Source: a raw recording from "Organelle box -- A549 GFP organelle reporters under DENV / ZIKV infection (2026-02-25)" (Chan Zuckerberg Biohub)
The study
Live human lung adenocarcinoma A549 cells, each well carrying one GFP-tagged organelle marker, were imaged in 3D on a spinning-disk confocal in Dengue-infected, Zika-infected and two uninfected wells. The collection allows organelle markers and cell shape to be compared across these conditions.

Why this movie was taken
It is one field of the Zika virus well D2, one of 9 fields filmed there with this marker; nobody chose it for what it shows. Left panel: GFP-tagged MAP1LC3B, a marker for autophagosomes, as a maximum projection that may not span the whole cell depth (gamma 0.7; brightest parts can saturate). Right panel: label-free phase of the same field, one plane. There are only 4 frames, at 0, 6, 12 and 18 h after the first; filming began a few hours after virus was added, dose not given. Scale 0.352 µm per pixel as stated. No channel reports which cells are infected. Cells can move, divide or detach unseen between frames. Bleaching, drift and focus are uncorrected. Fields of one well may overlap and are not independent replicates.

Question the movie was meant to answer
Do the amount and distribution of the MAP1LC3B signal, and the number, shape and appearance of the cells, change over 18 h in a Zika-infected well, and how do they compare with the uninfected and Dengue wells?

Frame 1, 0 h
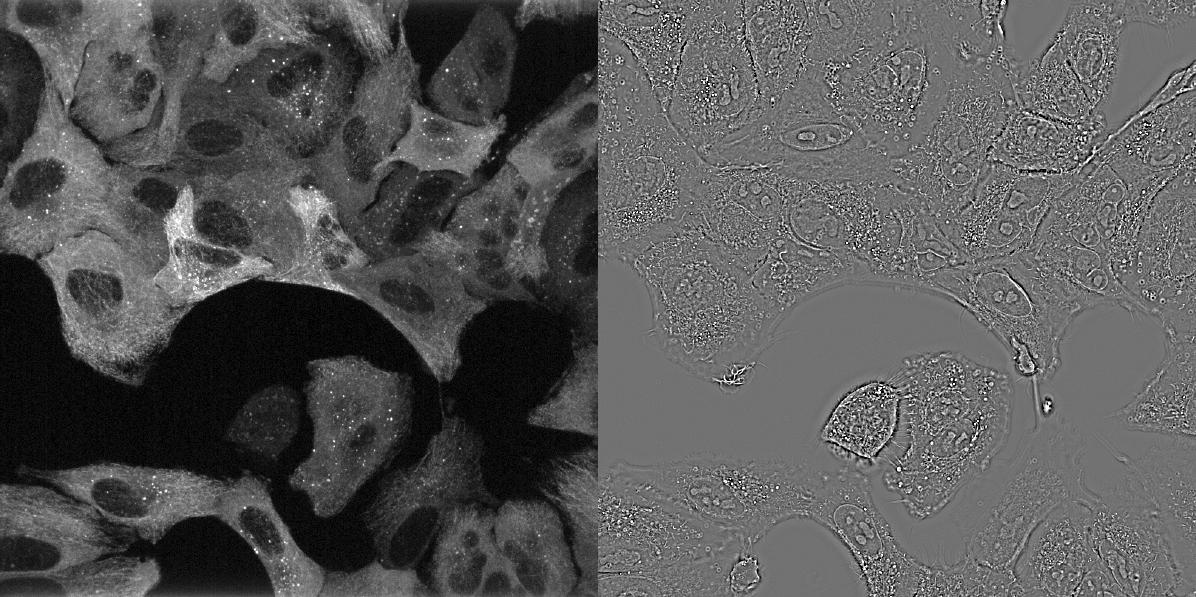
These A549 cells carry GFP-tagged LC3B, which reports autophagy by changing location. Its unlipidated form is soluble in the cytoplasm. When autophagy starts, LC3B is attached to lipid on growing autophagosome membranes and gathers into puncta, which disappear as autophagosomes fuse with lysosomes and the GFP is quenched or degraded. More puncta can therefore mean faster formation or slower clearance. Zika replicates on remodelled ER membranes, and in other work it both induces autophagy and cleaves an ER-phagy receptor, so the 18 h course asks whether this balance and cell survival shift.

At this first time point, hours after virus addition, most LC3B is still diffuse, with lower signal over the nuclei and a fine fibrous texture toward many cell edges, probably from LC3B's known affinity for microtubules. Most cells hold scattered puncta, compatible with basal autophagy or an early response. Expression differs widely between cells, so brightness alone says little about autophagy.

The cells are mostly flat and spread, forming a sheet with smooth, concave free edges, probably under contractile tension. Several have lobed or multiple nuclear profiles. One small, dim, compact cell beside a spread neighbour has a refractile border; it may be weakly attached, dying or preparing to divide. Nothing here identifies infected cells.

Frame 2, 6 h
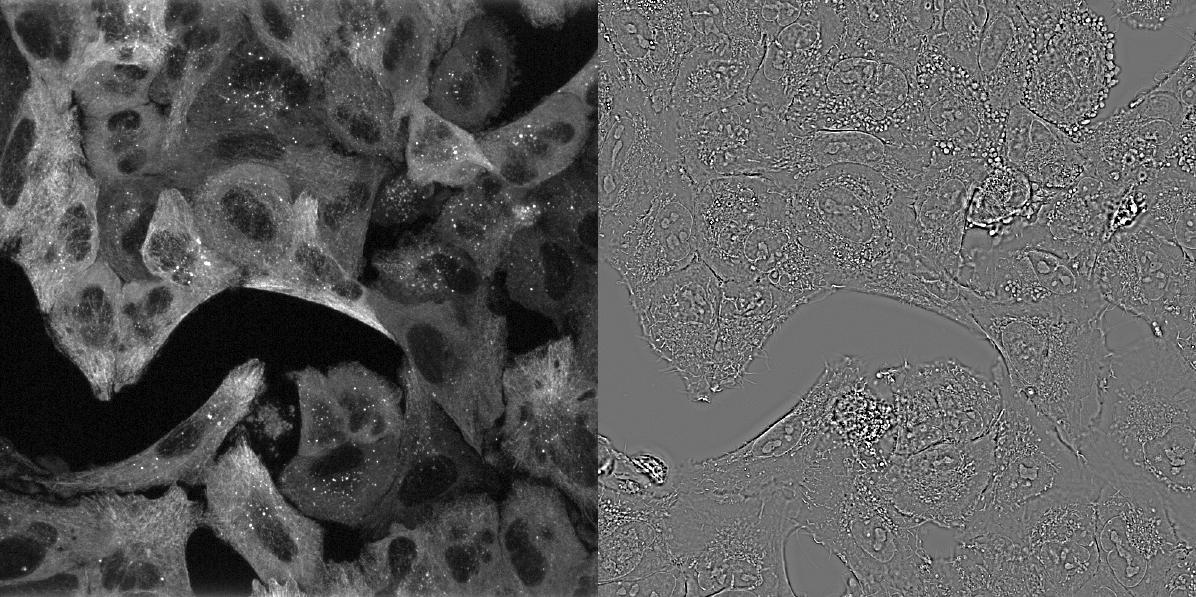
The A549 cells are still spreading and moving, and they have closed much of the open space, with cell cover rising from about 72 to 83% of the field. Cells now bridge the gap between the upper and lower groups, where only a fine strand ran at 0 h, while the upper sheet keeps its smooth concave edge, still lined by aligned LC3B-bright fibres, consistent with sustained tension.

Some cells are failing meanwhile. Where the small compact cell sat, there is now a refractile, granular body with clumped LC3B fragments, so of the earlier options, death now looks most likely. A narrow cell squeezed between neighbours has also gone, and a compact refractile body with a bright LC3B clump lies in its place, probably its remains. Within the sheet, a dim cell full of fine puncta has rounded up behind a smooth border beside a new opening; retraction or early death could explain this. Two dim cells nearby are ringed by bleb-like vesicles but stay spread, so they are not clearly dying; an intact cell in an uninfected field of this experiment also shows such a ring. Infection could contribute, but background death cannot be excluded.

LC3B remains mainly diffuse. Puncta cluster beside the nucleus in some cells, as expected if autophagosomes travel along microtubules toward lysosomes, but there is no clear field-wide rise. Several cells now occupy the isolated cell's place; division or migration could explain this.

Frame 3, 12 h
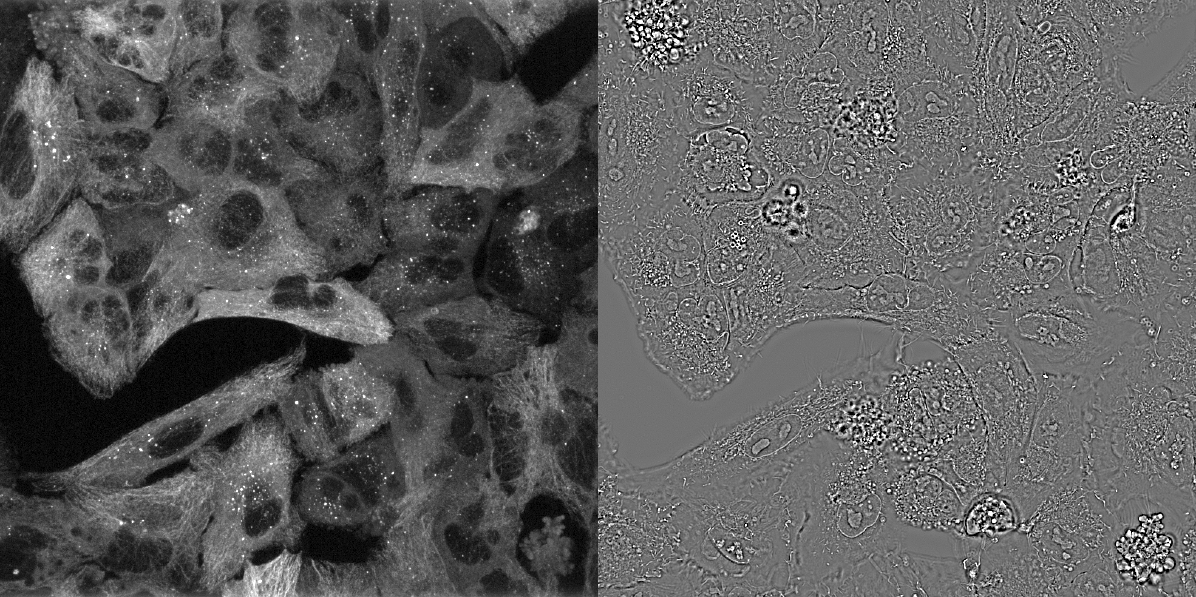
More A549 cells are now dying, while the survivors keep spreading. Near the lower edge, a cell has broken into a cluster of rounded blebs that hold weak LC3B signal, where an intact cell lay at 6 h. This form suggests apoptosis. A second large blebbed body lies in the upper sheet, and refractile granular bodies have risen from about four to about nine across the field, most with little LC3B. Zika cytopathic effect is plausible, but crowding or background death could also contribute.

The two dim cells ringed by vesicles at 6 h now lie flat without that ring, so their blebbing was probably transient, although a cell in the lower group is now ringed in the same way. Living cells have also spread into the space around the earlier granular corpse, whose refractile remains persist without obvious LC3B fragments. One cell in the upper sheet shows small clear pockets just inside a refractile border, possibly early vacuoles or a border pulling away from its neighbours.

The spindle-shaped cell has extended toward the upper sheet, narrowing the gap, and the edge cell has broadened, though its edge stays concave.

LC3B puncta look more numerous in some cells, especially beside one lower nucleus. Autophagosome formation may have risen there or clearance slowed, but the density of bright puncta over the whole field is unchanged from 6 h, and most LC3B remains diffuse.

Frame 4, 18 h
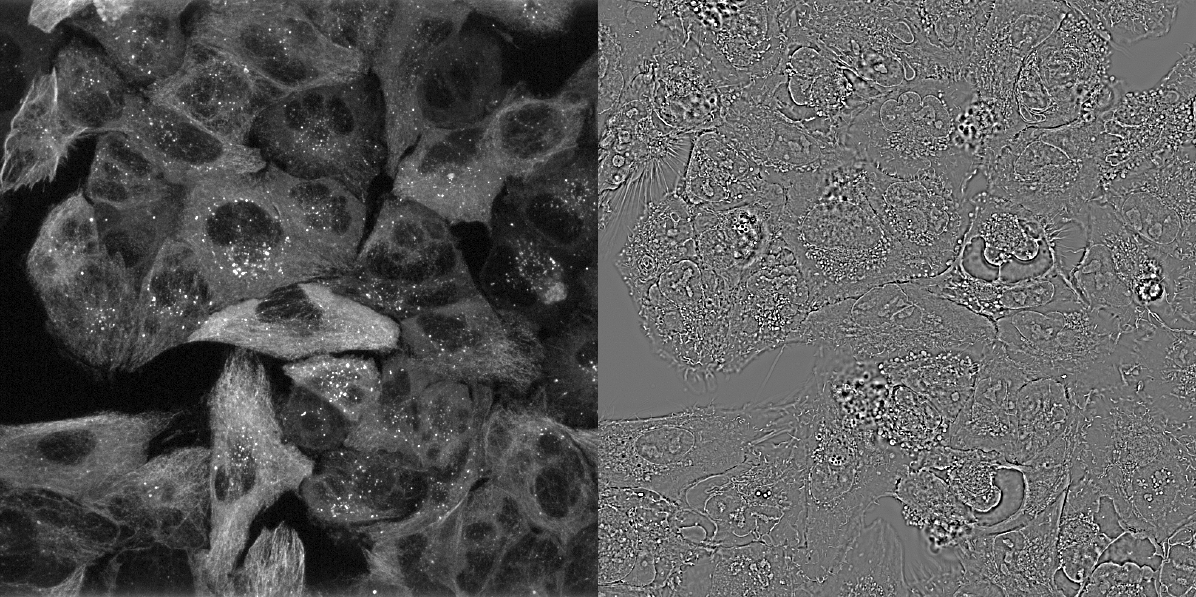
LC3B puncta are now brighter and more numerous across much of the A549 sheet, the clearest shift so far. The density of bright puncta has risen about 1.7-fold since 12 h, and still rises when the most striking cell is left out. That large cell, with one round nucleus, had scattered small puncta at 12 h and now holds a dense cluster on one side of it, about 40 within 15 µm of the nuclear centre against 12 before, consistent with autophagosomes collecting near the microtubule-organising centre. Two neighbours along the free edge have looser groups. Faster formation or slower lysosomal clearance would both fit. Zika is plausible, but crowding or nutrient depletion could also act, and diffuse LC3B persists.

Smooth-bordered clear compartments now lie against granular cell bodies in at least five places, some crescent-shaped and the largest about 30 µm across. LC3B is scarce in them but above the level of bare substrate, so they are probably large vacuoles or fluid-filled spaces covered by thin cytoplasm. Zika makes ER-derived vacuoles in other cells [PMC6971992], but nothing here shows their origin.

Net spreading has given way to rearrangement. The spindle-shaped cell has pulled back, apparently leaving fine retraction fibres, so its approach to the upper sheet was reversible. An elongated neighbour now reaches that edge instead. At the sheet's outer margin, a spread cell has contracted to a spiky form, trailing a fan of retraction fibres and opening a gap.

The blebbed corpse at the lower edge has gone, probably detached, and cells, some with clear compartments, occupy its place. Other granular bodies persist in similar number, without clear evidence of accelerating death.

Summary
A549 cells carry soluble LC3B and recruit it to autophagosome membranes; puncta reflect the balance between formation and lysosomal clearance. At 0 h LC3B was mostly diffuse and faintly fibrous, with scattered puncta, in a sheet with tensed free edges. By 6 h the cells had spread from about 72 to 83% cover and bridged the gap between groups, while a small compact cell had become a granular body with LC3B fragments. By 12 h another cell had blebbed apart, probably by apoptosis, and refractile granular bodies had risen from about four to about nine; puncta looked more numerous in a few survivors but not across the field. At 18 h bright puncta were about 1.7 times denser over the field than at 12 h, and a large cell held a dense cluster beside its nucleus. Its puncta also roughly doubled within 25 µm of the nuclear centre, so short-range gathering alone probably does not explain it. Smooth clear compartments had appeared beside granular cell bodies in at least five places. The blebbed body at the lower edge was gone, one marginal cell had contracted, and the gap between groups had narrowed. The apparent retraction of the spindle-shaped cell is less certain, because a 6 h interval does not secure its identity. The sheet survived.

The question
Partly. Bright LC3B puncta rise from 5.0 to 7.2, 7.0 and 11.8 per 1000 µm² of cell area at 0, 6, 12 and 18 h, so a field-wide rise is clear only in the last interval; most LC3B stays diffuse. Between 12 and 18 h a Dengue field rises strongly (7.7 to 15.2), a second Zika field only slightly (8.4 to 9.4), and three uninfected fields do not clearly rise (6.4 to 6.9, 13.9 to 9.2, 13.0 to 12.0). The uninfected fields already span 7 to 12 at 18 h, so this field differs in trend, not in final level. Cell cover also grows in every field examined, so spreading is not special to infection; net cell number cannot be separated from division, migration and loss. Granular corpses are more frequent here and in the second Zika field than in the uninfected fields, where dividing cells are seen. The uninfected fields were much sparser, each condition is one or two wells, infected cells are not identified and autophagic flux is not measured, so none of these differences can be assigned to Zika.

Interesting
1. At 18 h, at least five places show smooth, clear, LC3B-poor compartments around or beside granular material in phase. They could be large vacuoles, which Zika induces from the ER in other cells [PMC6971992], or fluid-filled spaces beside contracting or engulfed cells. A Dengue field has unmistakable rings of vacuoles around nuclei at 18 h but not at 12 h, and three uninfected fields have none, which favours vacuoles without proving them. Confidence is moderate that they are new, low for their origin. Phase z-stacks, ER and fluid-phase dyes, and viral antigen staining would separate these.

2. A bright LC3B clump coincides with a refractile body at 6, 12 and 18 h, where a narrow LC3B-bright cell was squeezed between neighbours at 0 h. It ends up within the outline of a dim, living cell, about 27 µm from its 12 h place. It may be an engulfed corpse, perhaps with LC3B on the phagosome, or debris lying on top. Persistence is fairly sure, engulfment uncertain. Mixed differently labelled cells, lysosomal dyes and ATG16L1 mutants could test it.

3. The large cell's puncta went from scattered to clustered beside the nucleus between 12 and 18 h, within a wider rise. Clustering is clear, though cell identity is only probable. Minute-scale imaging, a tandem mCherry-GFP-LC3B reporter with bafilomycin, and envelope or NS3 staining would distinguish transport, formation and blocked clearance, and show any link to infection.

